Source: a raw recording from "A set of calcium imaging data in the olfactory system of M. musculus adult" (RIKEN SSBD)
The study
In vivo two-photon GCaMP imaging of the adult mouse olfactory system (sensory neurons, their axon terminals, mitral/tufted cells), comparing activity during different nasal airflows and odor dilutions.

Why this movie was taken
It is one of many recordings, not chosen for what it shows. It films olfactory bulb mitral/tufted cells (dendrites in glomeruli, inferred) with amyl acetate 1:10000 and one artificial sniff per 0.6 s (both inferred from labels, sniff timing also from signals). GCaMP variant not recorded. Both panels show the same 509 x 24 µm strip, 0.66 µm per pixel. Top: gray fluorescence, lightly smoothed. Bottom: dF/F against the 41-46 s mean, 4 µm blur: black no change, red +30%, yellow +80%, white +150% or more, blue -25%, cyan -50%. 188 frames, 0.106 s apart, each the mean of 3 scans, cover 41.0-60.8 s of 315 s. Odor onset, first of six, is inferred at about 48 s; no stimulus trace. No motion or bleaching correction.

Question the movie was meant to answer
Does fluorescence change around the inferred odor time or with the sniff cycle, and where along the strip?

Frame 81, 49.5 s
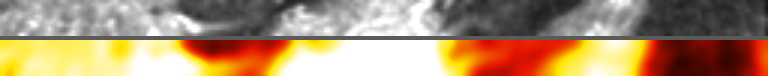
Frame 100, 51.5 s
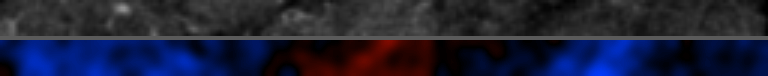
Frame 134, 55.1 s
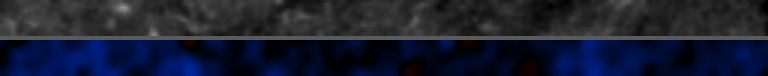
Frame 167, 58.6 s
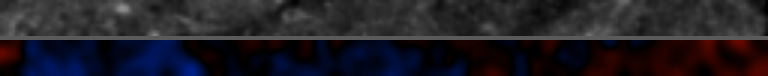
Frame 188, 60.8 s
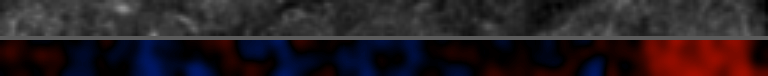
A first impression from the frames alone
The weakly odor-tuned far-end glomerulus gains airflow-paced signal late after odor. Seen: this sharply bordered patch barely follows the odor (about 10-15%) and sits near or below its mean around 52-54 s. Its sniff-paced peaks then grow, from weak at 56.8 s to about 14-17% at 59.6, 60.2 and 60.8 s, while neighbouring stretches remain slightly low. Inference: slow disinhibition, rebound, or a gradual increase in mechanically driven sensory input could raise its gain. Its opposite direction to the suppressed neighbour is what a slow redistribution of inhibition might produce. A slow focal change could also do it: a faint vertical process near the outer edge becomes clearer late in the movie.

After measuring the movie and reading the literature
One glomerulus pulses harder after an odor
In one odor presentation, one barely responding patch of a mouse's olfactory bulb pulsed about a third more strongly with each artificial sniff from around the odor onward, but the pulses did not clearly keep growing afterwards, and nothing here shows that the odor caused the change.

What could not be tested comes first. This is one glomerulus in one odor presentation. The other five presentations, an air-only run and a focus control were not available, so neither cause nor mechanism is established.

Each glomerulus collects input from one type of sensory neuron, and many pulse with every artificial sniff even without added odor. The first reader proposed that a weakly odor-responsive glomerulus slowly gains such pulses late after odor, perhaps by slow disinhibition.

The patch does end higher. Pulse amplitude is 7.4 percentage points before odor and 9.9 after (difference CI 1.4 to 3.4). All 16 post-odor cycles exceed the pre-odor mean, though only 9 of 16 exceed the pre-odor maximum. The gain is present at every pixel and becomes a loss beyond the neighbour's border.

The late growth is not supported. Late and early post-odor amplitudes do not differ significantly, there is no significant trend over the 16 cycles (p 0.33), and cycles at 50.3 and 52.1 s are as strong as any late one. Sniffs every 0.6 s sampled every 0.106 s land on different phases and can look like growth. Only the mean creeps up (0.34% per s, p 0.024, uncorrected).

Nor is the timing tightly tied to the odor. A step is the best simple description, but its time lies anywhere in 46.6-51.6 s, and a ramp across the whole movie is only modestly worse. My earlier wording, that the change came at the odor, was too strong.

Two of three odor-driven stretches clearly lost pulse amplitude (10.4 to 6.8; 8.6 to 6.9), the third not significantly. Of two weakly driven stretches one gained and one did not change. Reduced lateral inhibition could do this. Against it, the far patch did not fall back as the neighbours recovered, the mean rise also appears under continuous airflow, and another stretch nominally doubled its pulses before odor (2.1 to 4.1, CI just including zero). A spontaneous change is therefore nearly as likely as an odor effect.

Motion does not readily explain it: shifts stayed within 0.2 pixel and the gain did not follow fixed structure. Late sharpening of an outer line leaves an axial shift possible. Undivided gray values show the same rise, so the baseline division did not create it. The short excerpt leaves slow swings unjudged.

Airflow-paced activity is established, and slow or suppressive inhalation-linked responses are described in PMC8059884. I found no report of an after-odor gain in air-paced pulses of a weakly driven glomerulus, but the probable source paper was not readable. The decisive test is the same plot over all six presentations and an air-only run.

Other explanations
1. Spontaneous or slow gain change unrelated to odor (about 35%). For: one event; change time not resolved from odor onset; a ramp across the whole movie fits nearly as well; the mid stretch nominally doubled its pulse amplitude before any odor (2.1 to 4.1, CI -0.1 to 3.8); mean rise also under continuous flow. Against: the patch itself was fairly steady before odor and neighbours changed at the same time.

2. Recording-wide trend in flow, arousal or anesthesia (about 10%). For: late means rise together in far and recovering neighbours. Against: the gap keeps its amplitude and neighbours' amplitudes fall below baseline.

3. Focus or lateral drift (about 10%). For: the outer line near column 745 brightens 14% late with local contrast x1.8 (noisy, 0.7-1.3 before odor), high-pass energy rises to 1.12. Against: shifts of at most 0.2 px, uniform gain, sign change at the border, no tie to fixed structure (r 0.13). Axial shift is untested.

4. Residual weak odor excitation (about 10%). For: highest mean at 50-51 s. Against: mean falls back by 51.3 s while amplitude stays raised.

5. Aliasing of sniffs by 0.106 s frames: explains the apparent late growth in the stills, not the fitted difference.

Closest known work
Nearest opened: PMC8059884 (passages): glutamate input to mitral/tufted cells shows facilitating, adapting and suppressive inhalation-linked responses, some returning slowly after odor; suppression mostly matches reduced input. Differs: about responses to odor, not air-paced gain in a weakly driven glomerulus after odor. That, in one case, is all that is left as new.
PMC12506969 (passages): summarizes Iwata 2017 as glomerulus-specific airflow oscillations whose phase shifts with odor. No post-odor gain in the passages.
PMC7378796 (passages): sniff-locked mitral/tufted and sensory neuron signals, including without odor. Same pacing; no after-odor gain in the passages.
PMC3027679 (passages): deodorized airflow alone paces rat mitral/tufted cells. No lasting effect of odor in the passages.
PMC4254087 (passages): rat mitral cells show long spontaneous bursts, entrained to breathing, that strengthen over 20-30 s. Supports rival 1; single cells.
PMC11908152 (passages): models interglomerular normalization. No after-odor gain in the passages.
PMC4585128 (opened, no match to my words; abstract reports habituation after 30 s odor). PMC8275716 (opened, no match). PMC6367436 (not opened; abstract: lateral inhibition from few scattered glomeruli). PMC6596515 (not available).

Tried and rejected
Gray-panel dF/F for size: inflated about 2.9 times. Growth read from single frames: sniff sampling beats. Late-only change: 13-19 BIC worse than amplitude step plus mean ramp. Lateral and sniff-locked motion: at most 0.2 px between epochs, 0.05-0.07 px within sniffs in the patch. Clipping: no zero pixels in the patch, 0.05% saturated overall. Continuous-flow movie as a test of pulse gain: cannot test it. Step time: could not be pinned to the odor. First drift script failed, rerun as a check.

Processing: dF/F divides by one fixed baseline, so it cannot create a change of amplitude over time; undivided gray-level amplitude also rises, 23.1 to 30.7. The mean of 3 scans lowers pulse height equally before and after. The 4 um blur mixes borders; the suppressed neighbour would lower, not raise, the far patch. The 19.8 s excerpt is the real limit: with 7 s of baseline, slower spontaneous swings cannot be judged.

